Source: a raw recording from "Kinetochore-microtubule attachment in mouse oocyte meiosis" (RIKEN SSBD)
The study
The authors ask how the stability of kinetochore-microtubule attachments is regulated in space and time during meiosis I in mouse oocytes, including the parts played by kinases and phosphatases.

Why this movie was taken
It is one of several recordings of oocytes expressing a regulatory subunit of the phosphatase PP2A (B56, B55 or PR72) fused to three mEGFPs, apparently so that the subunits can be compared. Here it is B56, by the folder and file names; no other treatment is stated. Left panel: confocal fluorescence, a maximum projection of 17 planes 1.5 µm apart, so depth is lost; green is the B56 fusion, magenta is H2B-mCherry (chromosomes). There is no separate kinetochore or microtubule marker. Right panel: transmitted light, middle plane only. Each field is about 30 µm (0.068 µm per pixel). There are 64 frames about 15 min apart, from 0 to 945.9 min; 5 are missing and black. The meiotic stage at the first frame is not recorded. Whole-field jumps are probably the microscope re-centring. Images are smoothed, gamma 0.8, with fixed contrast per channel for this movie, so weak signal may be mostly background; bleaching is uncorrected. The recording was not selected for what it shows and may be uneventful.

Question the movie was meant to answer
Where is the B56 fusion relative to the chromosomes, and does its distribution change over time?

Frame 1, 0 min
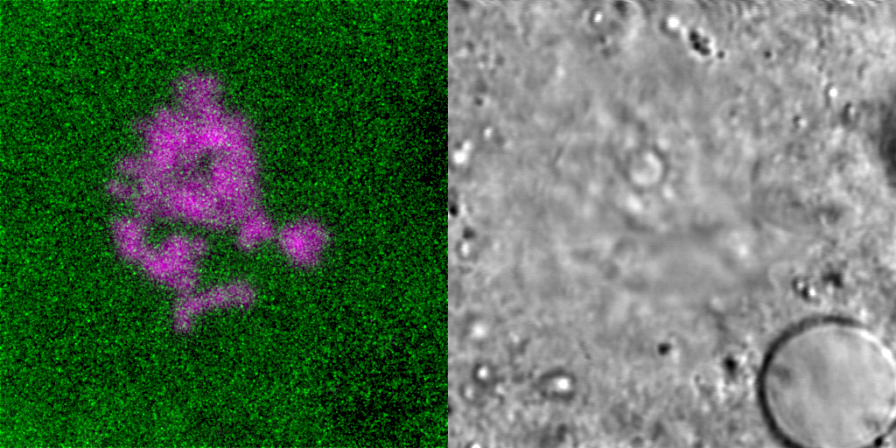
This is a mouse oocyte in meiosis I, with 20 pairs of homologous chromosomes (bivalents) to divide. After the nuclear envelope breaks down, microtubules assemble around the chromosomes into a spindle without centrioles, and over several hours kinetochores exchange wrong attachments for correct ones. From other work, Aurora kinases destabilise attachments by phosphorylating kinetochore proteins, while PP2A opposes them. Its B56 subunits target the phosphatase to centromeres and kinetochores, through partners such as BubR1 and shugoshin. The movie asks whether and when the B56 fusion gathers there.

The bivalents are condensed but not aligned: H2B-mCherry shows an irregular cluster about 15 µm across, with a few separate at its edge and no metaphase plate. Transmitted light shows no clear nuclear boundary, only smooth, organelle-poor cytoplasm around them, so the envelope has probably broken down recently and this is early prometaphase. The gap in the main clump matches a small round body, possibly a nucleolar remnant. The large smooth sphere nearby may be an oil droplet left by microinjection.

B56 shows no foci on the chromosomes. Its weak, grainy signal is spread through the cytoplasm, and some of it may be background, so low kinetochore levels cannot be excluded.

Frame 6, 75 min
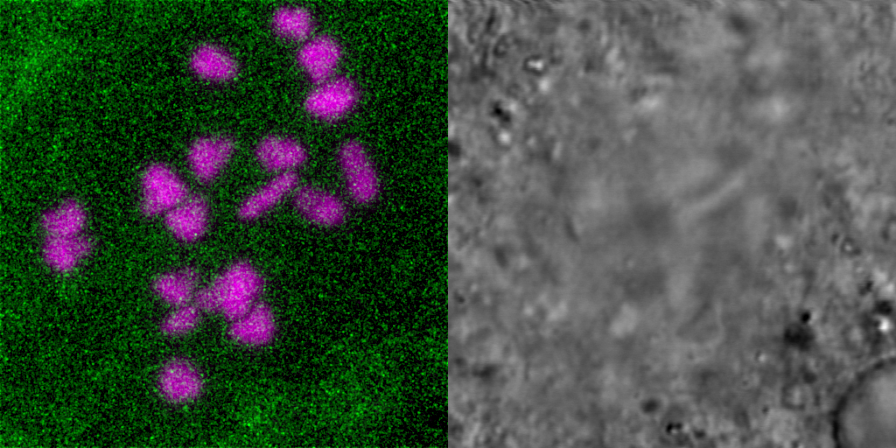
The oocyte is resolving its chromosome cluster into separate bivalents, as expected in early prometaphase I. By 15 min H2B-mCherry already shows distinct bodies within the clump. By 45 min most stand apart, and they now span about 25 µm, with sharper edges that suggest further compaction. Most of the spreading came between 15 and 45 min; later changes are mainly rearrangements. In other mouse oocyte work, growing microtubules push bivalents outward before they gather into a belt and then a plate. That probably drives the spreading here, though microtubules are unlabelled. No plate has formed.

The earlier note dated envelope breakdown too confidently: at 15 min a faint round border about 20 µm across still surrounds the chromosomes, either the envelope or its remnant. It is lost by 75 min, so breakdown may have been completed during this interval.

B56 still forms no foci on the separated bivalents. Its signal looks slightly lower among them than in the outer cytoplasm at 75 min, but its overall level fluctuates, so this is not clearly redistribution.

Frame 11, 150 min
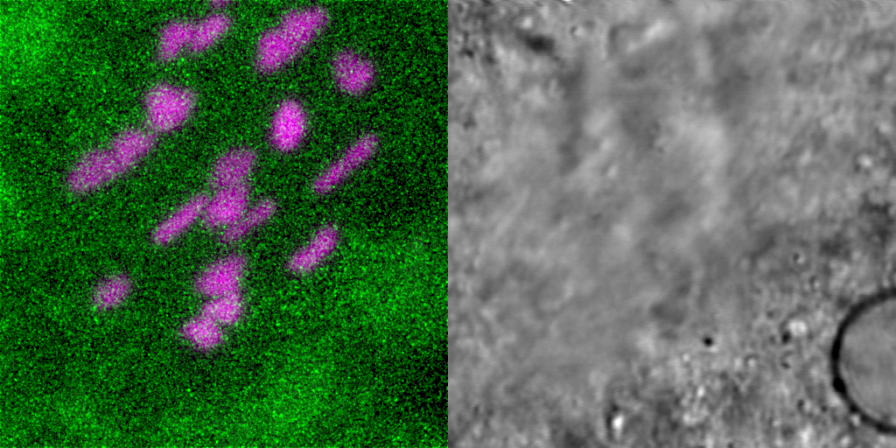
The bivalents are starting to orient along a common axis, which suggests that the spindle is becoming bipolar. At 90 min a couple of bivalents in the middle of the group already lie parallel. By 120 min three slender ones share that oblique direction, and by 150 min several more do, some drawn out to about 5 µm. The simplest reading is that homologous kinetochores are being pulled toward opposite sides while chiasmata hold the homologues together. Tension is not measured, though, and rod-shaped bivalents could look similar once aligned. Other bivalents remain rounded, either unstretched or seen in another orientation. The group is still widely scattered, with no plate, so orientation is running ahead of congression.

B56 now contrasts more clearly between regions: brighter in the granular outer cytoplasm, dimmer in the smooth zone around the chromosomes. This supports the difference suspected at 75 min, probably because organelle-rich cytoplasm is kept out of the spindle region, although autofluorescence could contribute. No repeatable B56 foci mark the bivalent ends, where stretched kinetochores would be expected.

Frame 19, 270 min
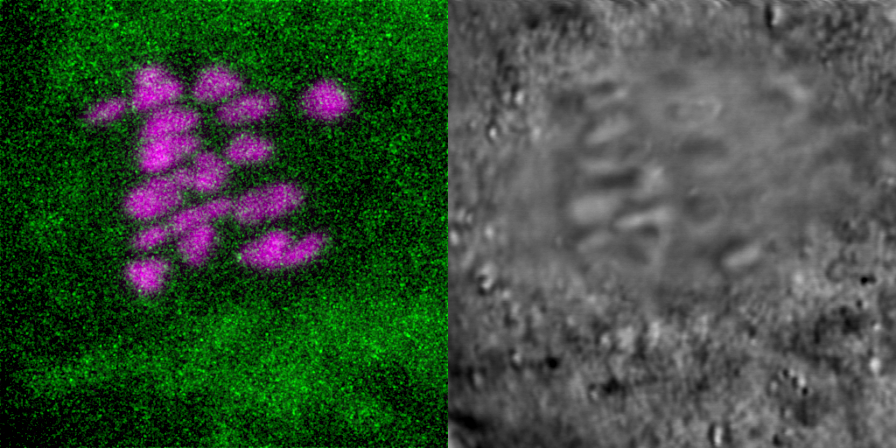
The bivalents are now congressing, with their common orientation already in place. Until 195 min they stayed scattered over at least 25 µm, many stretched along one oblique axis. By 255 min the group had shrunk markedly, and at 270 min most sit in a loose band about 16 µm tall across that axis. Several lag to one side, one well apart, so there is no tight plate yet.

Probably, plus-end motors and bi-oriented kinetochore fibres draw them toward the equator of a bipolar spindle. Transmitted light fits this: a smooth, organelle-free zone with faint lengthwise streaks surrounds the bivalents and becomes more sharply bounded. The axis also turned by roughly 30°, though spindle and whole-oocyte rotation cannot be separated here.

B56 remains lower in the spindle zone than in much of the surrounding cytoplasm. One speck at a bivalent tip at 270 min is isolated and within the noise, so congression proceeds without detectable B56 accumulation at kinetochores.

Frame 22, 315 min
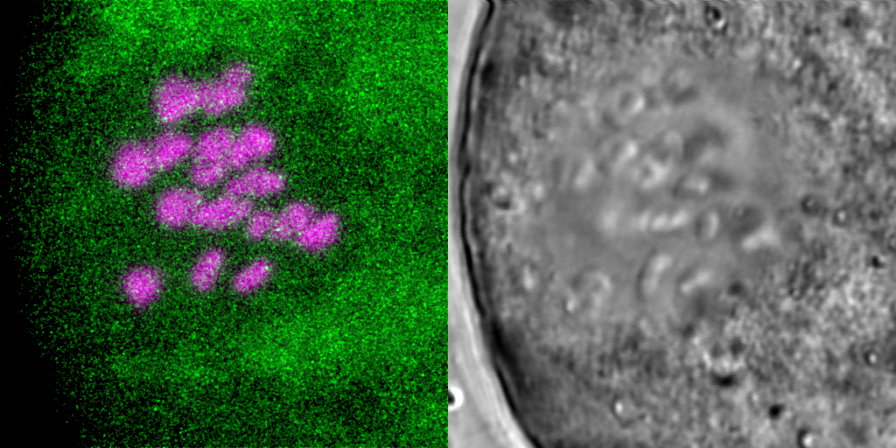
The spindle is approaching the cell surface along its long axis. The nearby cortex enters view and comes within roughly 6 µm of the closest bivalents, with the smooth spindle zone now just inside it. This probably begins the actin-dependent migration that, in mouse oocytes, places the first division off-centre and yields a small polar body. Oocyte rolling could also shorten the apparent distance.

Congression continues without a tight plate. The bivalent well apart at 285 min is closer to the others at 300 min and no longer a distinct outlier at 315 min. Meanwhile the parallel array of 285 min loosens into uneven groups, with several bivalents still trailing, so attachments or positions are probably still being adjusted, although rotation and projection may contribute.

B56 may be starting to gather on the bivalents. Until about 255 min its signal over chromatin was equal to or below that of the spindle zone beside it; from 285 to 315 min it is slightly above, while H2B-mCherry changes little. A few grains are brighter than their surroundings, but they are too sparse to assign to bivalent ends, so this is a hint rather than clear recruitment. The darkness outside the oocyte shows that the diffuse signal comes mostly from the cell, as fusion or autofluorescence, rather than camera background.

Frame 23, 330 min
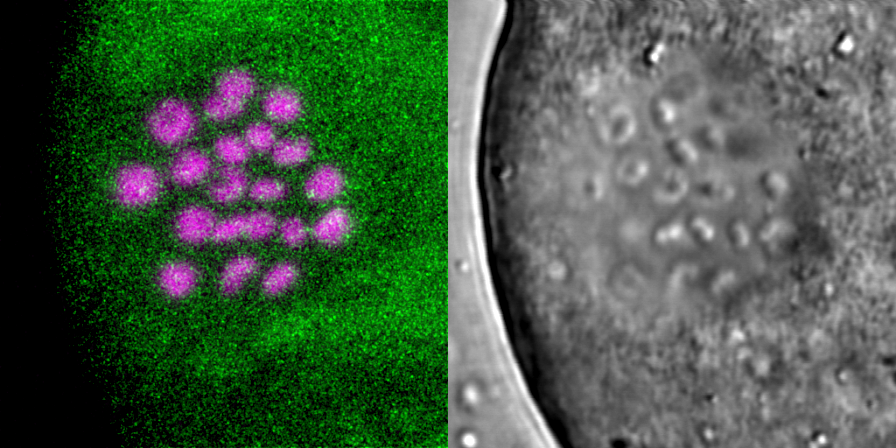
The spindle has probably tilted so that we now look nearly down its axis, rather than the bivalents having dispersed. The bivalents open from overlapping clumps into roughly 20 separate, mostly rounded bodies, close to the expected count, spaced across a disc about 16 µm wide. The group is no wider than at 315 min, and the trio at one edge keeps its arrangement, which favours turning over detachment. Bivalents stretched between poles would look round end-on; simultaneous loss of tension could look similar, but seems less likely. Whether the spindle or the whole oocyte turned is unclear, and projection hides how flat the belt or plate is.

The 315 min idea of migration along the spindle's long axis is therefore weakened: the cortex stays about 5 µm from the nearest bivalent and may face the spindle's side.

B56 now marks the bivalents weakly. The spindle zone is still dimmer than the surrounding cytoplasm, but within it small bright B56 grains fall on chromatin more often than between the bivalents, and chromatin as a whole is slightly brighter than the zone next to it. They probably report phosphatase reaching kinetochores or centromeres, where it would oppose Aurora kinases. End-on kinetochores overlie the chromatin, so paired spots cannot be resolved.

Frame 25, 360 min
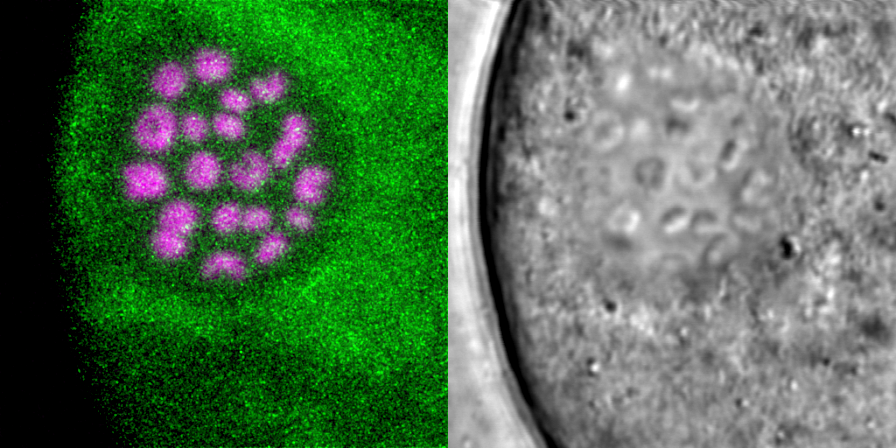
The spindle is being held in its turned orientation while the bivalents rearrange within it. From 330 to 360 min the roughly 20 bivalents stay mostly rounded and spread across a disc about 15 µm wide, which strengthens the end-on reading over a brief flip. The outline becomes rounder, neighbours shift by a few micrometres, and bivalents occupy the centre as well as the rim, so this does not look like a simple hollow belt. Depth is lost, so plate flatness remains unknown. A bivalent with a dim centre and a curved one at the edge may show chromosome arms joined by chiasmata. The nearest cortex stays 5–6 µm away, so no approach is detected.

B56 keeps gathering on the bivalents. At 345 and 360 min chromatin is roughly a sixth brighter in B56 than the spindle zone just beside it, and the strongest grains across 330–360 min are about four times as dense on chromatin as next to it. H2B-mCherry hardly rises, and an oocyte expressing B55 instead shows no such excess, so bleed-through is unlikely. B56 at centromeres and kinetochores, where shugoshin and BubR1 bind it in mouse meiosis (PMC7787666), is the simplest reading, although pairs are not resolved.

Around this, a rounded dim zone is bordered by brighter cytoplasm. In other mouse oocytes ER and mitochondria surround the spindle (PMC6959240), so organelle-associated fusion or autofluorescence could explain the border.

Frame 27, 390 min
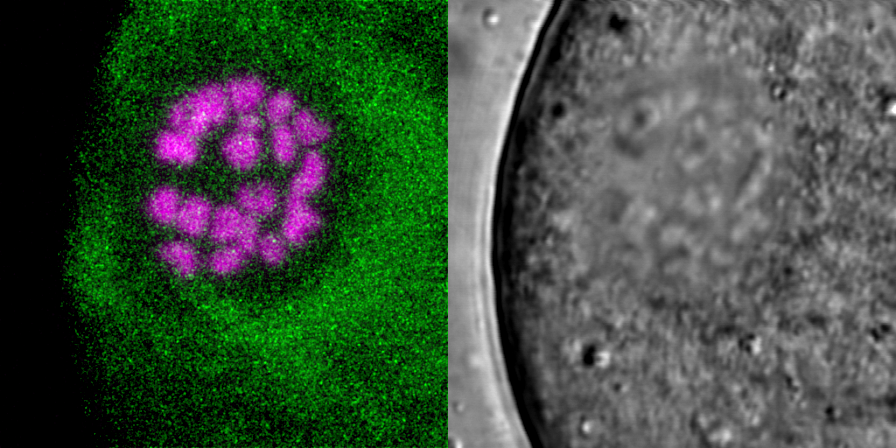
The bivalents are drawing closer together within the spindle while it stays roughly end-on. Their group shrinks from about 14 by 16 µm to 13 by 14 µm, mostly by 375 min, and neighbours that were separate at 360 min touch or overlap by 390 min. A simple tilt should shorten mainly one dimension, so shrinkage in both suggests real compaction, probably as the spindle narrows or bivalents settle at the equator. Some tilt could still add overlap.

By 390 min many bivalents form an arc around the rim and a chromatin-free gap opens toward the cortex, though a few remain inside. This is more ring-like than at 360 min, but still not a clean belt, and plate flatness stays hidden. The cortex remains about 6 µm away, so no approach is seen.

B56 dims through the cytoplasm while H2B-mCherry stays bright, so a general loss of signal is unlikely. Bleaching, lower fusion levels or moved organelles could explain it. The bivalents keep their B56 at first: at 375 min chromatin still exceeds the dim spindle zone as much as at 360 min. By 390 min that excess has roughly halved and fewer grains mark the chromatin, so B56 on the bivalents may be starting to fall as the group compacts.

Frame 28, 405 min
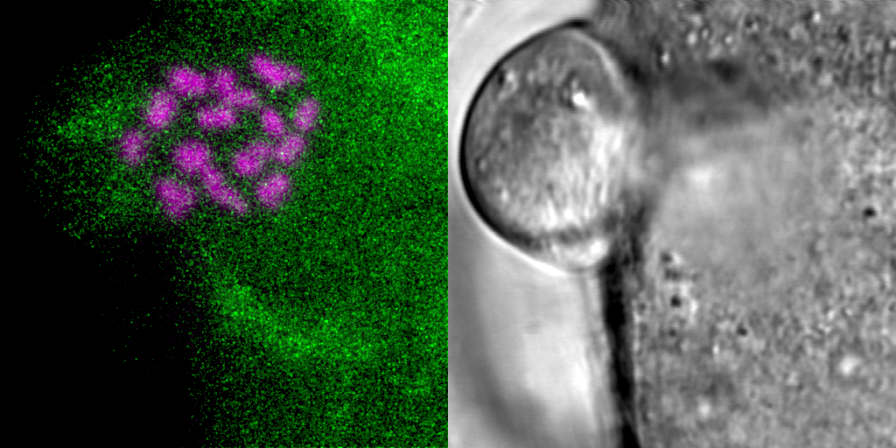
The oocyte has probably entered anaphase I and begun extruding its first polar body. The cortex beside the bivalents was smooth at 390 min. A rounded bulge about 12 by 17 µm now projects there, with indentations on both sides of a broad, blurred base, so separation looks incomplete. Rolling or refocusing may have brought some of the bulge into view.

The chromatin straddles that base in projection, and it looks like one separated set rather than whole bivalents. The pieces are about two-thirds the size of the bivalents counted end-on, about 17 can be counted, and total projected H2B-mCherry falls to about 60% of its 390 min value. About 20 chromosomes of half the chromatin are expected in each set once homologues part. The sister set may lie out of view or outside the stack; a change in depth could also dim the chromatin, so this is strong but indirect evidence.

The constant cortical distance I stressed earlier was misleading: an end-on spindle could have had one pole near the surface above or below.

B56 signal enters the bulge and borders an enlarged dim zone on the oocyte side. The chromosomes no longer stand out in B56 against the signal around them, as if it left or was diluted at anaphase, though the new view limits this comparison.

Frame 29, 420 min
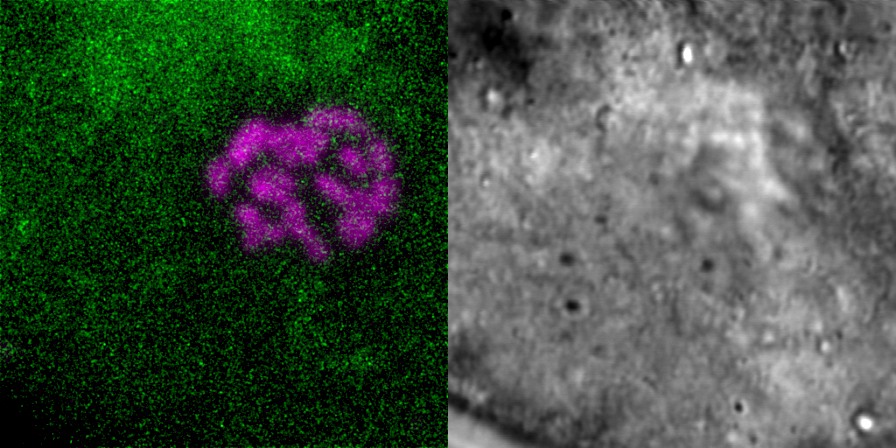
The chromosomes have drawn together into a partly fused mass, consistent with anaphase or telophase I chromatin clumping, though the two sets have not been seen together. The separate pieces of 405 min now merge into thick, curved strands around small gaps, and the group shrinks from about 13 µm to 13 by 10 µm. One side is brighter in H2B-mCherry; the other is a fainter, rounded loop. Total projected H2B-mCherry is only about half that of the bivalents at 390 min, so this is more likely one ring-like set seen obliquely than two overlapping sets. Individual chromosomes can no longer be counted reliably.

The bulge is no longer in view, and granular cytoplasm now fills the transmitted-light plane. The field has shifted and the oocyte has probably rolled or been refocused, placing the bulge above, below or outside it, so this is not evidence that the polar body was reabsorbed.

B56 is bright in one patch of cytoplasm beside the chromatin and dim elsewhere, perhaps partly because of the new view. Fine grains overlie the fainter loop, but the chromatin as a whole is no brighter than its surroundings, giving no clear chromosomal B56 at this stage.

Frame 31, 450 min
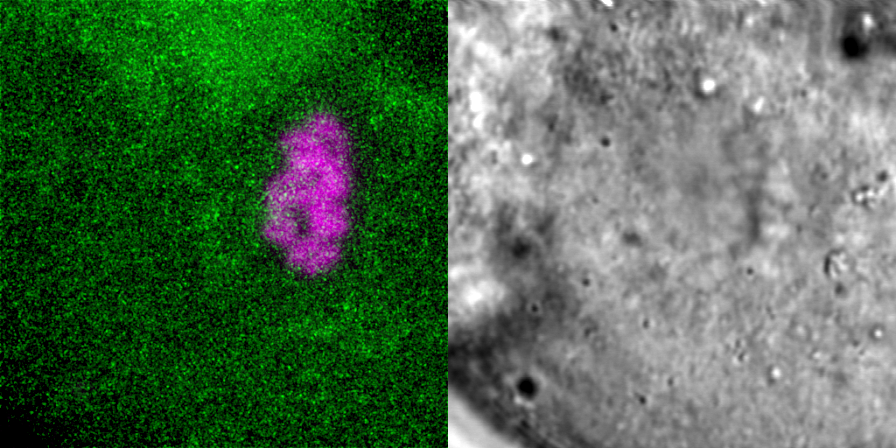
The homologous chromosomes have now separated into two sets, so the oocyte has gone through anaphase I. At 435 min H2B-mCherry shows a curved plate about 12 µm tall and, at least 21 µm away across a chromatin-free gap, a second mass cut off by the field edge. This settles the division that was only inferred at 420 min. The views differ too much between frames for the speed of separation to be read. A contrast boundary between the sets in transmitted light may be the cleavage furrow.

By 450 min the view has moved to one compact set, about 6 by 11 µm, whose chromosomes have largely merged; its partner is probably out of view, not lost. Whether this set belongs to oocyte or polar body is unclear.

B56 shows no midzone band between the separated sets. At 450 min its grains over chromatin rise with the surrounding cytoplasm and form no distinct foci.

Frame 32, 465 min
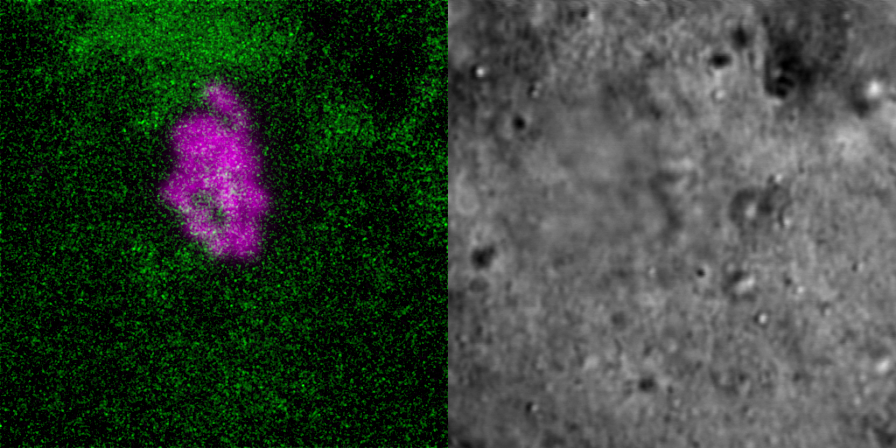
The retained set of chromosomes in view stays condensed and clumped, with no sign of a nucleus re-forming. The set still has the same small gap near one end, so it is probably the same group, shifted by re-centring. It now measures about 7 by 12 µm, slightly larger than at 450 min, and a lobe projects from the opposite end, perhaps a chromosome or two less tightly packed. Slight turning could do the same. Other mouse oocytes go from anaphase I into meiosis II without an interphase nucleus, which fits, but no second spindle is identifiable. In transmitted light the smooth zone lies mostly on one side of the chromatin, possibly the remaining spindle.

B56 dims in the nearby cytoplasm, yet its grains persist over the chromatin, densely around the gap, as at 450 min. That weakens my statement that they simply follow the cytoplasm. They cover only one half of a set that is bright in H2B-mCherry throughout, which argues against bleed-through. Centromeric PP2A-B56, which protects sister cohesion, is one possibility, but centromeres should be spread through the whole set, so a patch of cytoplasm lying above or below is at least as likely.

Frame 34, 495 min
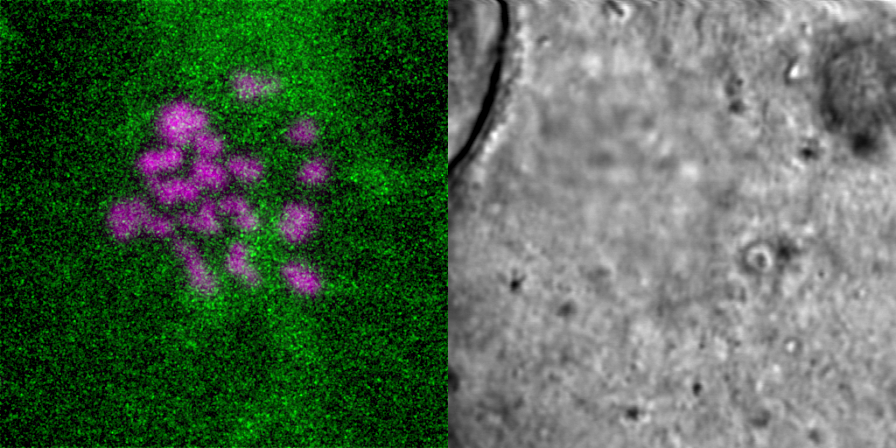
The chromosomes have come apart again without visible decondensation, so the oocyte has probably moved into prometaphase II. The compact set loosens into thick strands by 480 min, when material near the former lobe lies apart, and by 495 min I count roughly 17–19 discrete bodies across about 15 by 15 µm, close to the 20 dyads expected after homologue separation. Turning a flat plate face-on could widen it, but the group now exceeds its former 12 µm length in both directions, so real dispersal is likely. A forming meiosis II spindle may be pushing and pulling the dyads apart, though microtubules are unlabelled. The broad surrounding cytoplasm suggests that this set stayed in the oocyte.

B56 signal rises around and between the chromosomes, blurring the dim zone seen earlier. The dyads themselves are dimmer in B56 than the signal beside them, and the brightest patch spreads past the chromatin into the cytoplasm. This weakens the centromeric possibility raised at 465 min: the grains seen then probably belonged to cytoplasm above or below the set.

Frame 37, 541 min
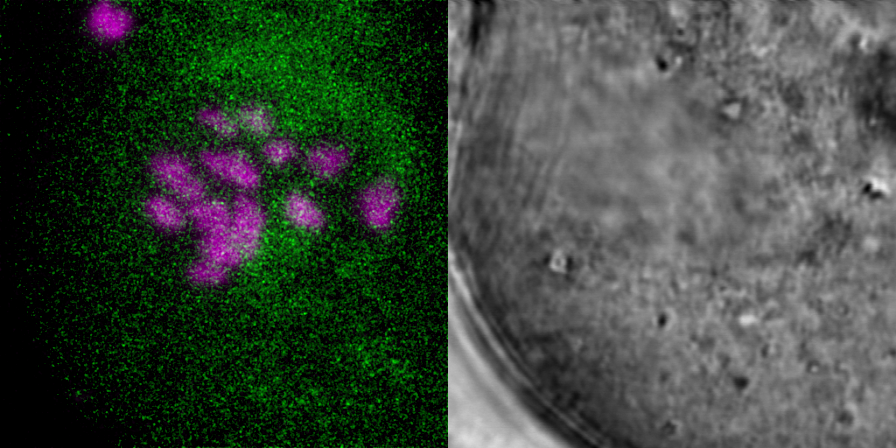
The oocyte is still in what looks like prometaphase II: its chromosomes keep rearranging without forming a plate. They span about 15–17 µm throughout, openly spaced at 510 min, partly lined up in a column at 526 min, then regrouped around an off-centre clump by 541 min. Microtubules are probably repositioning dyads that lack stable opposite attachments, although turning of the spindle could explain the transient column. Only about 12–14 bodies can be resolved, so overlap or loss from the stack is likely.

The cortex now curves around a smooth, granule-poor zone beside the chromosomes, strengthening the view that this set stayed in the oocyte. One bright H2B-mCherry body lies about 10 µm from its nearest neighbour; it could be an outlying dyad or polar-body chromatin.

B56 again appears lower around the chromosomes and brighter in the cytoplasm toward the oocyte interior, so the blurring at 495 min was temporary. Isolated bright grains do not repeat as paired foci, giving no clear centromeric recruitment.

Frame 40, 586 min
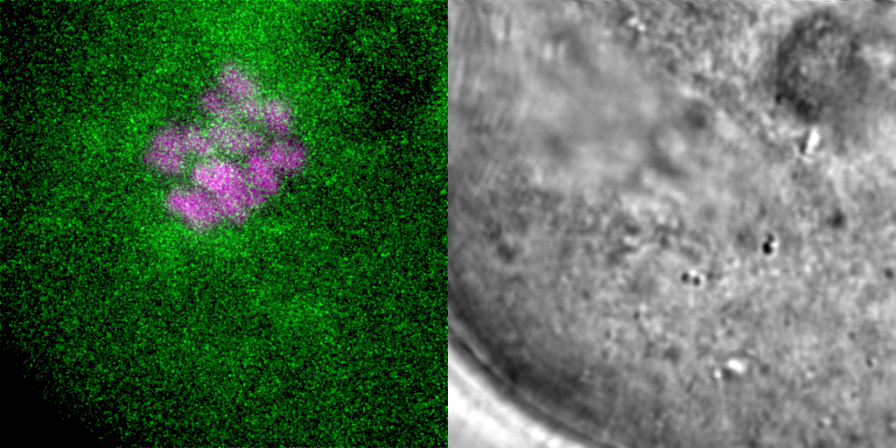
The oocyte is gathering its chromosomes closer together, probably as a meiosis II spindle takes shape around them. The group shrinks from about 17 by 12 µm to 11 by 12 µm by 556 min, then holds near that size while neighbours rearrange. Microtubule forces could be drawing in the outer dyads, although turning could also shorten the longer dimension. It remains a rounded cluster in a smooth, granule-poor zone, with no plate edge-on; a face-on plate cannot be excluded in projection.

The isolated chromatin body is still about 8 µm from its nearest neighbour at 556 min, then absent from 571 min. A brighter body at the cluster's near edge at 571 min could be it rejoining, but it may equally have left the stack, so dyad versus polar-body chromatin stays unresolved. It is at least as bright in H2B-mCherry as the dyads yet shows almost no B56 signal, so bleed-through between the two markers is very small.

B56 signal brightens throughout the cytoplasm by 586 min and again blurs the dim spindle zone. At 556–571 min it is slightly higher over the dyads than just beside them, mostly because of a patch at one end that extends past the chromatin; at 586 min the two are nearly equal. No paired foci form, so recruitment to the dyads is not yet clear.

